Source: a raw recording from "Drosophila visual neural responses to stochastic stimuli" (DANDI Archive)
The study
The authors altered ion channel expression in single neuron types of the fruit fly motion-detection circuit, to ask how the timing of excitatory and inhibitory inputs sets the speed tuning of direction-selective T4 (light edge) and T5 (dark edge) cells. The collection holds two-photon recordings made while flies viewed visual stimuli.

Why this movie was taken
It records Mi1 neurons, excitatory medulla inputs to T4, in the optic lobe of a living female Drosophila overexpressing the potassium channel slowpoke in Mi1 (Mi1_GC6f_slo). Other files include controls and slowpoke RNAi flies. One panel: GCaMP6f fluorescence (excitation 930 nm), brighter as calcium rises. The clip runs 0 to 59.69 s in 195 frames, each the average of 4 raw frames (7585-8364 of 10105), about 0.31 s apart. This timing assumes the stated 13 Hz; the series header says 3 Hz, taken to be an error. Fast changes are blurred by averaging. Stored frames appear already motion-corrected, so black margins or jumps may occur. Smoothing 1 px, fixed contrast, gamma 0.9, enlarged 2x; no bleaching correction. Scale, orientation and the stimulus during the clip are not recorded. Horizontal stripes or uniform flicker are probably stray stimulus light.

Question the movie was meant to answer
Does Mi1 fluorescence change over the clip, and if so where, when and how fast?

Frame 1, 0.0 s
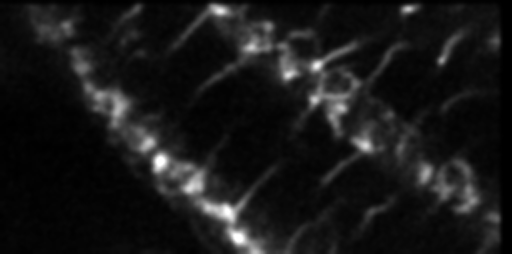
Mi1 neurons carry light-increment signals through the medulla, one cell per visual column. In other work, L1's glutamatergic output inhibits Mi1, so brightening, which quiets L1, depolarises Mi1. Its calcium then rises and it releases acetylcholine onto T4 dendrites in layer M10. Here the cells overexpress slowpoke, a calcium-activated potassium channel. The added potassium current should oppose depolarisation and may make responses briefer, altering the timing of excitation that T4 compares with its delayed or inhibitory inputs. GCaMP6f reports the calcium but low-pass filters it, and frame averaging blurs it further.

The frame shows repeated columnar neurites crossing a dark gap between two bands of arbors. Neurites continue beyond one band but appear to end in the other, beside an unlabelled region. That suggests M5 and the M9/M10 output terminals respectively, though the orientation is unrecorded. In the probable M5 band, some arbors form rings, perhaps surrounding the unlabelled core of a column.

The terminal band already holds bright, compact varicosities next to dimmer ones. One frame cannot separate higher calcium from more indicator, denser membrane or better focus, so this is only a starting point. Activity would appear as a terminal brightening and fading relative to its own baseline, perhaps at different times in columns viewing different points in space.

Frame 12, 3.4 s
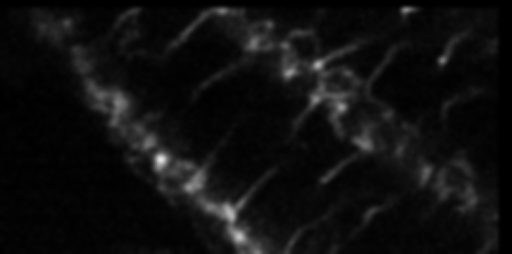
Calcium probably falls together in Mi1 neurons across all visible columns. Arbors in both bands brighten briefly at 1.5 s, fade back by 2.8 s, then lose about 30% within about 0.6 s. The bright terminal varicosities lose signal, and so do the ring-shaped arbors of the probable M5 band, with no obvious wave from column to column. A change this synchronous suggests a shared drive, such as a light decrement across the field: L1 would release more glutamate, hyperpolarise Mi1 and close its calcium channels. The stimulus is unrecorded, so that is a guess.

Across the interval both bands lose about two fifths of their signal. Most neurites crossing between them lose less, roughly a quarter, which argues against a uniform loss of excitation light. It need not mean that calcium entry is confined to synaptic arbors: one crossing neurite and several beyond M5 lose about half, and thin neurites may simply follow the arbors with a delay. A few neurites become easier to follow, so a small focal shift may contribute. A recovery in the same arbors would support activity; the decline alone cannot reveal slowpoke's effect.

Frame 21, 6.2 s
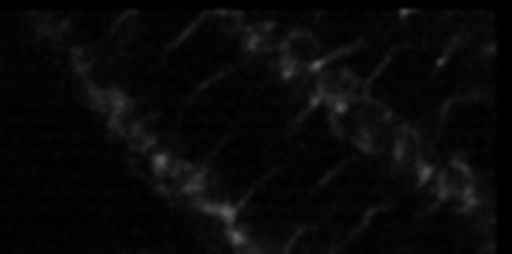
Calcium probably keeps falling in most Mi1 neurons, with no recovery yet. The terminal varicosities lose about a third of their remaining signal between 3.7 and 4.3 s, hold almost steady to 4.9 s, then dim more modestly to about 5.2 s and stay low. The decline outlasts GCaMP6f's usual decay of a few hundred milliseconds, so a single brief calcium transient clearing from the indicator would not explain it. Depolarising drive is more likely withdrawn in stages. The faint stray light over unlabelled tissue, probably from the stimulus, flickered until about 3 s and is now steady at an intermediate level. Sustained darkness is therefore unlikely; Mi1 may be losing the brightenings that had driven it.

The connecting neurites catch up: since 3.4 s they fall by about 60%, as much as the terminals. Their earlier stability was therefore largely a delay, not evidence that calcium changes only at synapses. At one end of M5 a ring and its neighbouring varicosity lose only about a quarter, which argues against a simple fall in excitation light. Tissue drift in depth could contribute, and slowpoke's role cannot be judged without control flies.

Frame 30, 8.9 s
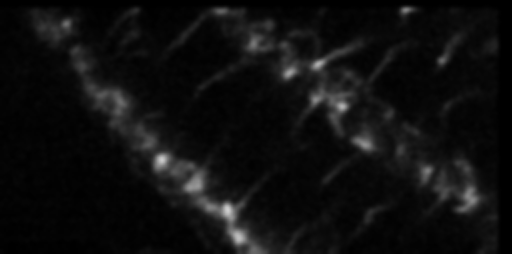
Mi1 calcium probably rebounds across all visible columns, as expected if a light increment quiets L1 and relieves its glutamatergic inhibition, letting Mi1 depolarise and admit calcium. Terminals sink slightly further until about 8.0 s, brighten modestly by 8.6 s, then jump within one averaged frame to 8.9 s. The rise is steeper than the staged fall, and its peak may lie ahead. The same varicosities that faded now recover, meeting the test set earlier and making bleaching an unlikely cause of the decline. Such a surge should increase acetylcholine release onto T4, although release is not imaged.

Both bands rise together without a visible wave, so the drive is probably shared. Terminals and several M5 varicosities gain most, while some neurites brighten less and a few stay faint, favouring calcium entry at synaptic arbors over brighter excitation alone. However, some M5 rings change outline and one dims in part, so a focal shift may contribute.

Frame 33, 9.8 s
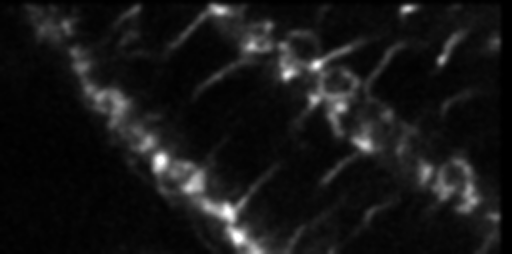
Mi1 calcium probably keeps climbing in all visible columns, with no plateau yet, as depolarising drive continues to outpace calcium extrusion. Terminals gain almost a third more by 9.2 s, pause for one averaged frame, then rise again to 9.8 s, when they are about 50% brighter than at 8.9 s. M5 arbors gain about as much. The pause matches a brief drop in the faint stray light over unlabelled tissue, which has begun to fluctuate again, so the stimulus is probably changing rather than holding one brightness. Slowpoke current may be limiting the rise, but that is a guess without control flies.

The connecting neurites now roughly double, after rising less than the arbors at first. They therefore lag the terminals rather than staying silent, perhaps because calcium reaches or enters these thin processes later. Two M5 rings, blurred at 8.9 s, also become sharper and more complete, probably as arbors around a column core come into focus. Some refocusing may thus be added to the later rise, and its speed is not a clean measure of calcium kinetics.

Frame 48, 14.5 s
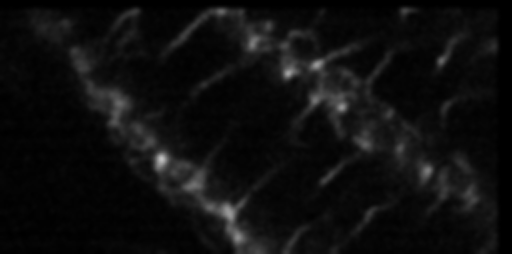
Mi1 terminals hold a high but fluctuating signal for about four seconds, building by about a third from 11.7 to 13.2 s, then lose more than half of it between 13.5 and 14.5 s. Calcium is probably high while depolarising drive lasts and falls when it ends. Over the unlabelled tissue, faint stray light fluctuates during the plateau and becomes steady from about 13.8 s, as if a flickering or moving stimulus had given way to a static one. Mi1 would then lose the brightenings that relieve it of L1's inhibition. A fall within a second is compatible with GCaMP6f decay after calcium entry stops, and is less staged than the first decline.

Tissue movement is added to this. The sharpest M5 ring loses its outline and the next ring becomes more complete, which calcium alone would not do. But terminals in every column lose about half or more while keeping their arrangement, and M5 arbors and neurites fall with them, the neurites later. A shift in plane would be expected to brighten some arbors as it dims others, so calcium remains the better explanation.

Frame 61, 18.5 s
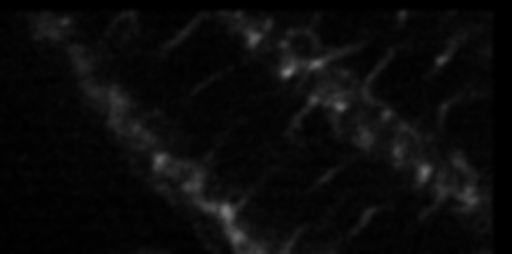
Mi1 terminals probably complete their second calcium decline and settle near a low. Their varicosities lose about a third more from 14.5 to 15.7 s, a little more by 16.6 s, then level off, regaining about a fifth at 18.5 s. A fall that slows into a floor fits calcium being extruded towards rest after depolarising drive is withdrawn.

The M5 arbors follow the same course. Both bands reach their floor by about 16.6 s, waver together and regain slightly at 18.5 s, so their calcium does not clearly part company. M5 keeps a somewhat larger share of its high-phase signal, perhaps from higher resting calcium, more indicator or more out-of-focus membrane. Connecting neurites start their decline later and keep dimming until about 17 s, ending at least as low relative to their peak as the arbors. Calcium therefore probably falls along the whole neuron, only later in the thin processes.

Stray light over the unlabelled tissue stays steady throughout. That fits a static stimulus between active periods, in which Mi1 receives no fresh brightenings. Some gap neurites shorten, so a little movement remains.

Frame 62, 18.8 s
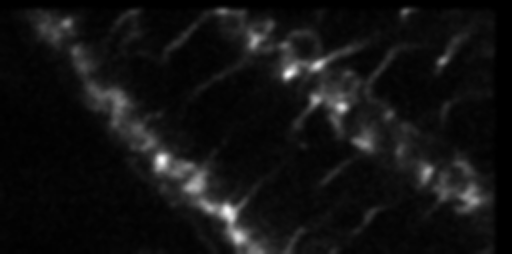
Mi1 calcium probably surges again in all visible columns, as if returning depolarising drive let calcium channels open. The terminal varicosities, low since about 15.7 s, more than double in brightness within one averaged frame while keeping their arrangement. M5 arbors nearly double.

This jump comes about 10 s after the one at 8.9 s, and the two main falls, near 3.4-4.3 s and 13.5-14.5 s, are also about 10 s apart. Such a repeat, with steep rises common to all columns, suggests a shared stimulus alternating roughly every 5 s, although it is unrecorded. Plain light and dark fits poorly: stray light over the unlabelled tissue was steady and intermediate through the low phase, but fluctuated above and below that level during the last high phase. A static screen alternating with flickering or moving contrast is more likely; each brightening would quiet L1 and relieve its inhibition of Mi1.

Some refocusing persists: two M5 rings become more complete while neighbouring arbors and a neurite beyond M5 fade. Connecting neurites brighten too, so calcium may also rise along them.

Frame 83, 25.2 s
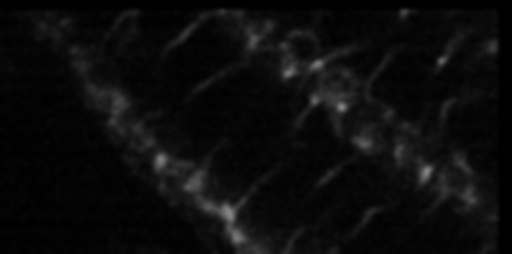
Mi1 calcium probably stays high for about five seconds and then falls in all visible columns as depolarising drive ends. Terminals brighten further to 20.0 s, sag by about a quarter by 22.2 s, recover fully at 22.8 s, then dim by about a quarter by 24.0 s and steeply by 25.2 s. This third fall comes about 10 s after the second, strengthening the case for a repeating drive. The sag is shared by both bands and the neurites, and coincides with a darker spell in the stray stimulus light, so it is probably a real drop in drive: fewer brightenings would leave Mi1 under stronger inhibition by L1.

Tissue movement partly follows the same cycle: one M5 ring, complete at 18.8 s, breaks up during the high phase and re-forms at 25.2 s, while a neighbouring ring sharpens and then blurs. The two end frames show largely the same arbors, yet the terminals are half as bright in the later one, which favours a real calcium fall. The connecting neurites differ little between those frames because they rise and fall later than the terminals, not because they stay unchanged; they halve between 23.1 and 25.2 s.

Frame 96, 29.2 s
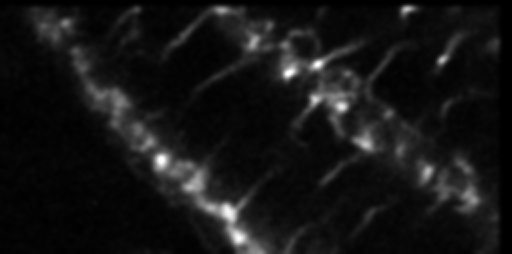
Mi1 calcium probably drains towards a low for about three seconds, then surges in all visible columns for the third time. Terminals dim gradually from 25.2 to 28.0 s, longer than GCaMP6f decay alone should take, so L1's inhibition may persist through the low phase. They partly recover by 28.6 s and roughly double by 29.2 s. The three surges, near 8.9, 18.8 and now 29 s, are about 10 s apart, which further supports a repeating full-field stimulus.

M5 arbors appear to lead: several varicosities there gain much of their rise by 28.6 s, whereas terminals make most of theirs afterwards. Since L1 contacts Mi1 in M1 and M5 in other work, depolarisation might raise calcium near the inputs first, though 0.3 s averaging leaves this tentative.

Most rings and terminals keep their arrangement, favouring calcium over refocusing. Even so, the ring at one end of M5 becomes more complete, its neighbouring varicosity barely gains after 28.6 s, and a neurite beyond M5 changes course, so some movement remains.

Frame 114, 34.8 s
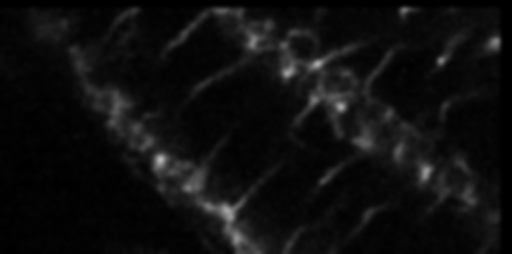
Mi1 calcium probably holds high for four to five seconds and then falls in all visible columns for the fourth time. Terminals brighten further to 30.5 s, waver, peak at 33.5 s, then lose over a quarter within one averaged frame and more than half by 34.8 s, about 10 s after the previous fall. The unlabelled tissue stays dark during the high phase, arguing against stray light as its main source, though its faint light fluctuates until about 33.5 s and then steadies.

In other work Mi1 responds to a five-second flash with a calcium peak that decays to a plateau within 2 s [PMC6845231]. Here no early peak decays, and the signal is greatest just before it falls, so a single step of light explains it poorly. Seconds of flickering or moving contrast that repeatedly depolarise Mi1, separated by static periods, fit better.

Several M5 varicosities dim noticeably at 32.9 s but recover fully by 33.5 s and then fall with the terminals, so they do not lead. Movement still confounds small changes: one M5 ring opens during the plateau and re-forms at the fall. Even so, terminals keep their arrangement, favouring a real calcium fall.

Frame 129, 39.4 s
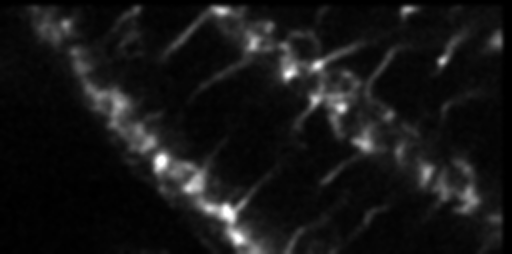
Mi1 calcium probably drains to a floor in all visible columns and then surges for the fourth time, as if L1's inhibition were imposed and then lifted. Terminals dim steeply until 35.7 s, slightly more by 36.3 s, then creep upward through 37.8 s, a change small enough to be focus alone. They brighten clearly by 38.8 s and roughly double by 39.4 s. This surge again follows the last by about 10 s, so a repeating drive remains the best explanation, while the surge's strength this late argues against substantial bleaching.

Terminals now lead: at 38.8 s they have gained clearly, whereas most M5 varicosities have barely changed. This undercuts my 29.2 s suggestion that calcium rises first near M5 inputs; the order may reflect focus or averaging.

One M5 ring keeps its outline throughout, favouring calcium over refocusing, although the end ring becomes more complete. Connecting neurites also dim and recover, suggesting calcium changes beyond synaptic arbors, or some shared movement.

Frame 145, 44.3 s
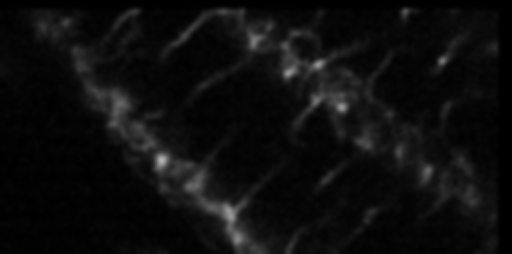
Mi1 calcium probably holds near its peak for about four seconds, then falls in all visible columns for the fifth time, as if depolarising drive were maintained and then withdrawn. Terminals brighten by about a quarter to 40.3 s, lose about as much by 40.9 s, then recover partly and stay fairly level to 43.4 s. They then lose half their brightness by 44.3 s, about 10 s after the previous fall. An abrupt end after a plateau suggests that the input stops, rather than Mi1 slowly adapting. Slowpoke current could help repolarise the cells, but without controls its share is unknown.

The terminals keep their arrangement through the drop, including the brightest varicosity and the branched arbor beside it. Most connecting neurites dim nearly as much, by 40-60%, and M5 by about half, so the calcium loss probably extends along the neuron rather than being confined to synapses. Movement again accompanies the fall: one M5 ring becomes more complete while its neighbour blurs and the end ring fragments. Rings changing at successive transitions suggest that the brain shifts with the stimulus, perhaps because the fly reacts to it.

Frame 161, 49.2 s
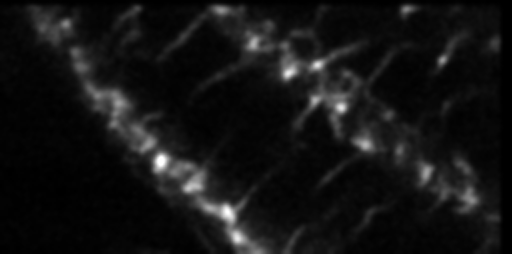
Mi1 calcium probably drains to a low in all visible columns, then surges for the fifth time, as if depolarising drive had ended and then returned. Terminals dim steeply until 45.8 s, waver near a floor, are still low at 48.6 s, then more than double within one averaged frame and reach three times their 48.3 s level by 49.2 s. The surge again follows the last by about 10 s, and its size makes substantial bleaching or lasting fatigue of Mi1 unlikely. Both bands rise between 48.6 and 49.2 s with no consistent leader.

The brightest varicosity and the branched arbor beside it keep their arrangement. A thin neurite near them is still faint and other connecting neurites have risen less than the terminals, which fits the delay they showed in earlier surges. Calcium may enter at the arbors first and reach the thin processes later. Movement still contributes: one M5 ring loses part of its outline as its neighbour sharpens into a loop. Some of the gain may therefore be refocusing, leaving slowpoke's effect on kinetics unresolved.

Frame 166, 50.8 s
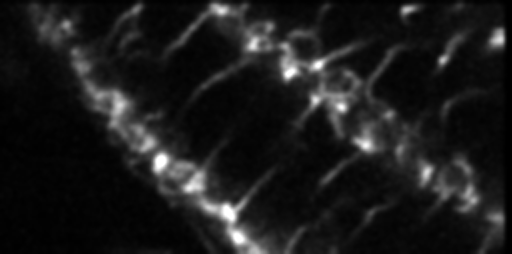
Mi1 calcium probably stays high in all visible columns early in this phase and is still building, while the tissue shifts slightly. Terminals dip about 10% at 49.5 s, as the stray stimulus light is briefly dark, gain almost a fifth by 49.8 s and brighten further to 50.8 s, about 30% above their level at 49.2 s. Renewed brightening after a dark moment is what relief from L1's inhibition would be expected to produce.

Between 49.5 and 49.8 s almost everything brightens: terminals, M5, the gap neurites and, most strongly, neurites beyond M5. Shared gains favour more calcium, now reaching the neurites that had lagged at the surge. Refocusing adds to it: the end ring of M5 closes into a loop, another ring sharpens, and one M5 varicosity dims against the general rise before recovering by 50.8 s. Both processes probably act here, and the strong gain of neurites beyond M5 cannot be divided between them.

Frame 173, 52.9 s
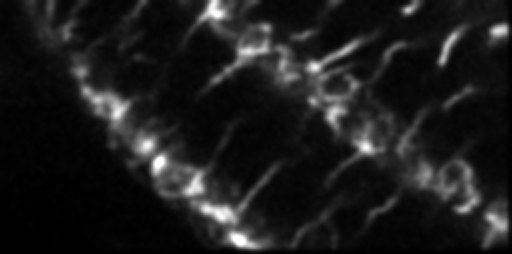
Mi1 terminals probably keep their calcium high in this phase, while the tissue moves to a different depth. Most terminals stay bright, wavering by 10-20% with no sign yet of the shared fall seen in earlier cycles.

The clear change begins between 51.7 and 52.3 s and continues to 52.9 s. One M5 varicosity loses over a third of its signal and another nearly loses its neurite into the gap, while the ring beside them sharpens and several neurites just beyond M5 roughly double. Such opposite changes in neighbouring arbors fit a new plane through the columns better than calcium. Terminals are affected too: one condenses into a compact bright spot, another lengthens, and those at one end of the band fade, so they are not immune to focus.

This is the largest shift in plane so far, and it comes in mid-plateau with the other terminals still bright. Most terminal signal therefore survives a clear change of plane, which makes movement a poor explanation for falls that dim every column together.

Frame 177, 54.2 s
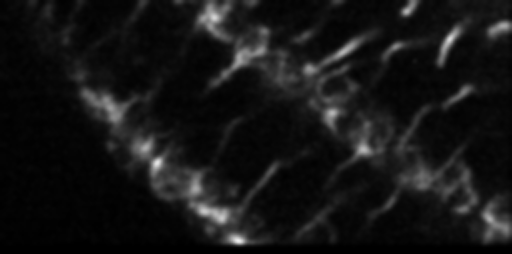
Mi1 calcium probably begins its sixth fall in all visible columns, as depolarising drive is withdrawn again. Terminals dim by about a fifth from 52.9 to 53.5 s, recover slightly at 53.8 s, then lose over a quarter within one averaged frame by 54.2 s. This comes about 10 s after the previous fall, so the repeating drive still explains the timing best. The stray stimulus light, fluctuating until about 53.2 s, becomes steady just before the drop, as if the active stimulus had ended. Signal remains above the earlier lows, so extrusion is probably incomplete. Less calcium should mean less acetylcholine reaching T4, although release is not imaged.

The terminals keep their arrangement, including the compact bright spot and the hollow beside it, so calcium loss probably dominates there. Movement continues: one neurite beyond M5 brightens and its neighbours dim only slightly, several gap neurites lose a quarter to a half, and terminals at one end of the band nearly leave the plane. These differences between neurites therefore reflect focus as well as calcium. In M5 the end ring fragments and a neurite emerges beside it, leaving the fall's exact size and speed uncertain.

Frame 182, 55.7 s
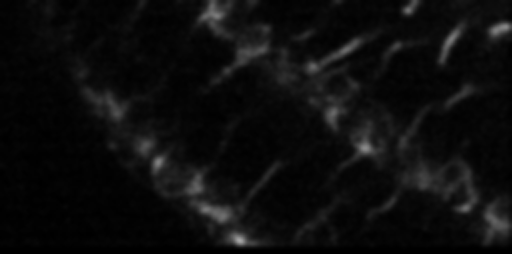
Mi1 calcium probably continues draining in all visible columns, as extrusion outpaces entry once depolarising drive is withdrawn. Terminals lose about 40% of their signal between 54.2 and 55.1 s, then dim only slightly to 55.7 s, half their starting level. This decelerating decay lasts about as long as the earlier falls. It is somewhat slower than GCaMP6f clearance alone is usually expected to be, so residual calcium entry or slow extrusion may stretch it.

The terminal varicosities and the faint loop of arbor between them keep their arrangement as they fade, which favours calcium loss over refocusing. The neurites beyond M5, still bright from the change of plane, now dim by almost half, as much as the terminals. Calcium therefore probably falls along the neurites too, not only at synaptic arbors. Most M5 arbors dim and one ring loses its outline, but one varicosity at the base of a gap neurite stays relatively bright. The end ring, fragmented at 54.2 s, closes into a loop from about 55.4 s as the neurite beside it fades, so some movement in depth continues.

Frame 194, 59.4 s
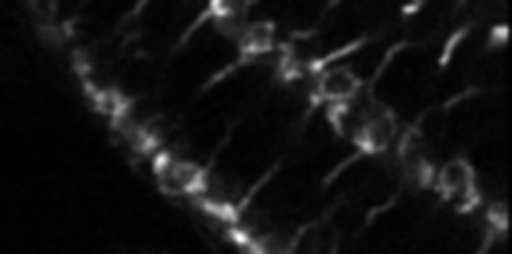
Mi1 calcium probably surges for the sixth time in all visible columns, as if depolarising drive returned and L1's inhibition lifted. Terminals stay low until 58.2 s, apart from a brief bump near 56.9 s, then brighten clearly by 58.8 s and more strongly by 59.4 s, about 10 s after the previous surge. Recovery this strong so late argues against lasting fatigue or substantial bleaching.

Movement and calcium separate usefully here. By 56.9 s one M5 ring closes and a neurite emerges beside a varicosity at the opposite end from the end ring; both largely persist through 58.2 s while the terminals are low. Sharper rings therefore do not by themselves produce the high signal, which favours calcium as the surge's main cause.

Terminals again gain before most M5 arbors, as at 38.8 s, further weakening my 29.2 s suggestion that M5 leads. Slowpoke's effect still needs control flies and the stimulus record.

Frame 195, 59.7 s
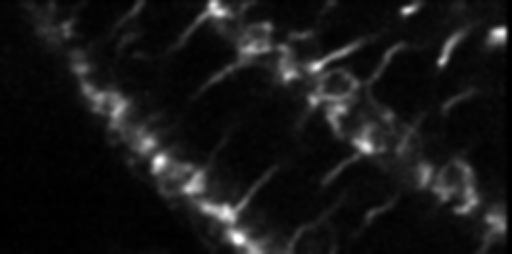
Mi1 calcium probably continues to rise in all visible columns at the start of this high phase, with entry still ahead of extrusion. Terminals, M5 arbors and connecting neurites each gain about 15% in the last 0.3 s, much as they gained in the two frames before. The surge has therefore not clearly ended, and terminals are still below the peaks of earlier cycles; the clip stops before a plateau.

Some tissue movement is probably mixed in. The large M5 ring changes outline while a neurite beside it becomes continuous into M5, and a gap neurite lengthens. In the terminal band, the faint loop fades along one side while the terminals flanking it brighten. Small opposite changes in neighbouring arbors fit a slightly new plane better than calcium, but the gain common to every compartment does not.

Across the clip, Mi1 signal repeats about every 10 s in all columns, so a shared drive remains the best explanation, with movement altering its apparent size and speed.

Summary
Mi1 neurons carry light-increment signals through the medulla to T4. In other work, glutamatergic inhibition from L1, with a GABAergic contribution, shapes their response: brightening raises Mi1 calcium [PMC6845231]. Here the signal alternates between high and low states in all visible columns. Falls are half complete near 3.3, 14.2, 24.3, 34.2, 44.1 and 54.1 s, and surges near 8.9, 18.7, 29.0, 38.9, 48.9 and 59 s. Each state lasts roughly five seconds. Faint stray light over unlabelled tissue, probably from the stimulus, fluctuates in the high states and is steady at an intermediate level in the low ones. The best explanation is therefore flickering or moving contrast alternating with a static screen, rather than light with darkness, though the stimulus record is missing.

Terminals in the probable M9/M10 band, M5 arbors and connecting neurites all take part, the neurites rising later. The tissue also shifts in depth, partly with the cycle: M5 rings open, close or fragment as the plane moves. Repeated recovery to similar brightness argues against substantial bleaching. A similar 10 s rhythm appears in another recording of this fly, in two other overexpression flies and, less regularly, in a control fly. Slowpoke overexpression is therefore not needed for it, and its effect on kinetics cannot be read from this fly.

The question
Yes. Mi1 fluorescence clearly changes, in both bands and every visible column, without a visible travelling wave, about every 10 s if 13 Hz is right (over 40 s if 3 Hz); the round period favours 13 Hz. High-state signal is about three to four and a half times the low state in terminals, two to four in most M5 arbors, and two and a half to five in neurites. Most of each surge takes 0.3-1 s. Falls take off half the signal in about 1 s, then continue for another 1-3 s.

Neurites reach half of their rise about 0.1-0.9 s after the terminals, so single frames near a transition make them look unresponsive. Frames 0.0 and 59.7 s are both high but sample a somewhat different plane. Movement and averaging leave the true amplitude and kinetics uncertain.

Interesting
1. Terminals stay high for four to five seconds and show no early peak decaying to a plateau, although Mi1 shows one within 2 s of a five-second flash in other work [PMC6845231]. The fluctuating stray light suggests ongoing contrast as the cause; altered adaptation under slowpoke is possible. The plateau is certain, its cause moderately so. Align it with the stimulus record, then compare identical steps and flicker in control, overexpression and RNAi flies.

2. Arbors change focus partly in step with the calcium cycle. The fly may move in response to the stimulus, shifting its brain. Movement is very likely, its link to the stimulus only moderate, since the largest shift begins in mid-plateau (51.7-52.9 s). Terminals then fell on schedule while the plane stayed displaced, so movement does not cause the falls. Co-express a calcium-insensitive red marker, image volumes and film the fly.

3. Connecting neurites follow the terminals late at surges, and often at falls, yet change as much. Calcium may enter at synaptic arbors and spread into neurites, or delayed refocusing may mimic this. Confidence is good for the delay and low for the mechanism; no consistent order separates terminals from M5. Ratiometric imaging at higher speed, with calcium channels knocked down in Mi1, would test it.

